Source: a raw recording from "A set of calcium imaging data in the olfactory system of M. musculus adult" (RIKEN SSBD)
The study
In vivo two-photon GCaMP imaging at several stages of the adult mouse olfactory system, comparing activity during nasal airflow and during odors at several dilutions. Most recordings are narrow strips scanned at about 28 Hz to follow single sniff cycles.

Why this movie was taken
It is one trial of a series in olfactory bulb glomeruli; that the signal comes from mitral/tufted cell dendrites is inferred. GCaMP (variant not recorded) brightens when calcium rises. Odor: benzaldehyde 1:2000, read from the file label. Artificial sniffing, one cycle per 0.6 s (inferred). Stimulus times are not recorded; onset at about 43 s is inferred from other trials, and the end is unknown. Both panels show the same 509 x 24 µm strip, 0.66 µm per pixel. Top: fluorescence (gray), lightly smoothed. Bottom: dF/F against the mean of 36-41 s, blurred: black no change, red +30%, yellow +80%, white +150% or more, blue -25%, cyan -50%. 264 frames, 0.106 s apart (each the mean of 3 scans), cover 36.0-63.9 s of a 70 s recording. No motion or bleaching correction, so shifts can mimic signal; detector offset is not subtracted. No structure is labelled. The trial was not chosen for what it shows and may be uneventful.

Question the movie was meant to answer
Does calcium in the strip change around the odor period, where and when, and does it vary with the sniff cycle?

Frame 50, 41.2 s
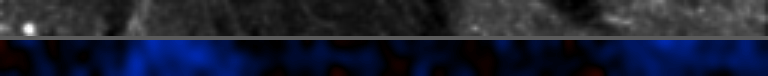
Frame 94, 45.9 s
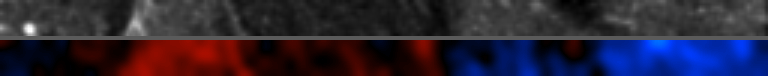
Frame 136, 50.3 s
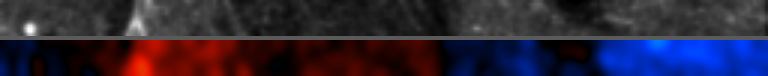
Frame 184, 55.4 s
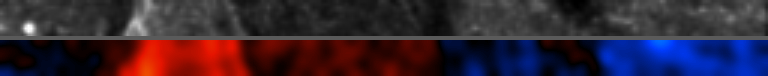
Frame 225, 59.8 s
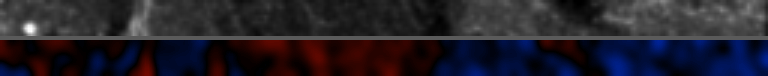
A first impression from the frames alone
Suppression nearly removes sniff cycling as well as lowering calcium. The swing falls from about 12% before odor to about 4% while calcium stays 16-22% below the mean; the kymograph shows an almost even suppressed band with faint streaks. The remaining fluctuations look roughly in phase with the excited territory: shallower suppression at 51.1 and 53.5 s during its peaks, deeper at 50.3 and 52.7 s during its troughs. Subtractive inhibition with an unchanged input would keep the swing unless calcium hit a floor. Loss of cycling suggests that receptor-neuron release is gated, or that airflow drive itself is lost. Other work found suppressed mitral/tufted calcium nearly always matched by reduced glutamate [PMC8059884].

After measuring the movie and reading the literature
Odor shrinks one bulb region's sniff rhythm
In one odor trial in one mouse, one patch of the olfactory bulb dimmed and its sniff-by-sniff flicker shrank to about a third but did not vanish, and what remained came roughly 70 milliseconds later in the sniff.

What cannot be tested comes first. There is one odor trial, no dilution series, no receptor-axon or glutamate signal and no drug, so the cause of this suppression stays open.

Glomeruli in this strip flicker with each artificial sniff before any odor arrives, presumably because airflow drives receptor neurons. During benzaldehyde the rightmost territory dims, its mean falling to -18.9% and its swing from 11.0% to 3.7%. The swing is below every pre-odor value in 16 of 16 cycles and falls by more than half in 8 of 8 column blocks. The rhythm is reduced, not lost: 5.9% against at most 1.0% at other frequencies (gray scale). Haze from neighbors and motion are too small to explain it, and averaging three scans costs only 5%, equally before and during odor.

The indicator was not at its floor, since the same tissue goes darker in the airflow trial. Airflow was not globally lost, since another territory's swing grew 1.5-fold. A third, slightly dimmed territory lost half its swing.

Mean and swing fall together, but not by one gain factor. Slopes differ between suppressed and unsuppressed states, and above the usual range scaling fails. I therefore withdraw strict proportionality.

The reader's inference goes too far. Subtraction predicts an unchanged swing only if output is linear. Neurons with spike thresholds can lose mean and swing together; a toy population gave 0.29 and 0.43. Shrinking rhythm therefore does not place the effect in receptor neurons. In the cited paper, suppressed calcium was detected more often than suppressed glutamate in anesthetized mice, and the authors leave room for inhibition between glomeruli.

Two details bear on mechanism, each from one event or trial. Suppression builds over two to three sniffs after a normal first odor sniff, yet ends within one sniff while the excited territory is still 33-49% up. Inhibition following that territory's calcium alone is therefore unlikely. And the remaining rhythm is late in 16 of 16 cycles, matching the excited territory's delay. Against the third territory it is about 44 degrees [32-57], or 73 ms; the raw value varied from 38 to 62 degrees with the assumed frame interval. After airflow, suppression brings no such delay (0 of 11 cycles over 25 degrees).

Suppressed mitral/tufted dendrites and odor-shifted sniff timing are both known topics. The nearest paper opened, PMC8059884, does not, in the passages read, measure sniff swing within a suppressed glomerulus. The probable source, Iwata et al. 2017, is about sniff phase and could not be read, so even the delay may be in print.

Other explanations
1. Inhibition of mitral/tufted cells with a spike threshold, about 40%. For: a toy population with spread thresholds under plain subtraction gave mean 0.29, swing 0.43 with no detector floor; unequal slopes in the data suit a nonlinear output. Against: symmetric rectification gives no phase shift (sniff-locked inhibition could).

2. Lateral inhibition from the measured excited territory, about 15%, a subset of rival 1. For: suppression builds 0.7-1.6 s after that territory rises. Against: the right territory rebounds to +5 and +20% while the excited one is still +49 and +33% (one offset event). Unseen glomeruli could be the source.

3. Receptor-level inhibition, adaptation or presynaptic gating, about 45%. For: mean and rhythm fall together; release within one sniff. Against: the first odor sniff is unreduced and the next only partly reduced, though odor build-up and indicator decay could explain that.

4. Constant subtraction with linear readout: rejected here. It predicts swing 1.00; 16 of 16 cycles fell.

5. Dark floor hiding the rhythm: under 5%. The rhythm is detected and the tissue goes darker in the airflow trial.

6. Global airflow loss: under 3%. Local obstruction over one receptor zone is not excluded; the third territory also lost half its swing.

7. Motion, focus or bleaching: under 3% for this within-trial, reversible change.

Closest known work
Nearest: PMC8059884 (opened), paired glutamate and calcium imaging of mitral/tufted dendrites. Same: suppressed calcium in glomerular dendrites. Different: it counts suppression; in the passages read it does not measure the sniff swing left during suppression. What is left as new is only that measurement, for one territory in one trial. The first reader cites the abstract correctly, but the Results say that in anesthetized mice suppressive calcium was detected more often than suppressive glutamate (1.8% vs 0.7% of pairs, p = 6e-6), and call the data consistent with interglomerular inhibition in a small fraction. It lists adaptation, receptor inhibition and external tufted cells as causes.

PMC6597857 (opened at passages): inhalation-linked suppression in mitral and tufted cells, detection dependent on baseline activity; single cells, slow inhalation.

PMC7378796 (opened at passages): odorless sniff-locking and odor timing; mostly patch recordings, few inhibited pairs.

PMC11908152 (opened at passages): suppression of mitral/tufted glomeruli grows with excitation elsewhere; no sniff-cycle gain in the passages read.

PMC7335155 (opened at passages): receptor-neuron antagonism; inhibitory responses in glomeruli and cell bodies.

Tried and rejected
Rejected: dark-floor clipping; motion and bleaching; 'swing nearly removed'. Spill of the excited rhythm: removing 10% of it leaves 2.6 of 3.6 units at 96 deg; removing the gap signal leaves 3.1 at 106 deg.

Withdrawn after re-test: a single proportional gain (slopes differ between states and scaling fails above 72 units). My first fit left out the airflow peak. Ratios of swing to mean above a floor of 33 were 0.36-0.46 in most blocks, but 0.28 in the first suppressed block, 0.52 in one pre-stimulus airflow block and 0.60-1.14 in the deepest airflow blocks. The 84 ms delay is replaced by about 73 ms because the absolute value depends on the frame clock.

Averaging: each frame is a mean of 3 scans, which cuts the 0.6 s swing by about 5% equally before and during odor and cannot make the loss. Black-level subtraction and lossy display affect the absolute percentages, not the within-territory ratio; both panels give the same drop. The excerpt starts at 36 s during a settling baseline, so windows from 37.2 s were used. Averaging over the territory could lower swing if its parts fell out of step, but 8 of 8 column blocks fell alone. A single optical plane cannot exclude mixed structures.

Searches for sniff gain during suppression found no direct match; one was refused because the quota was spent.

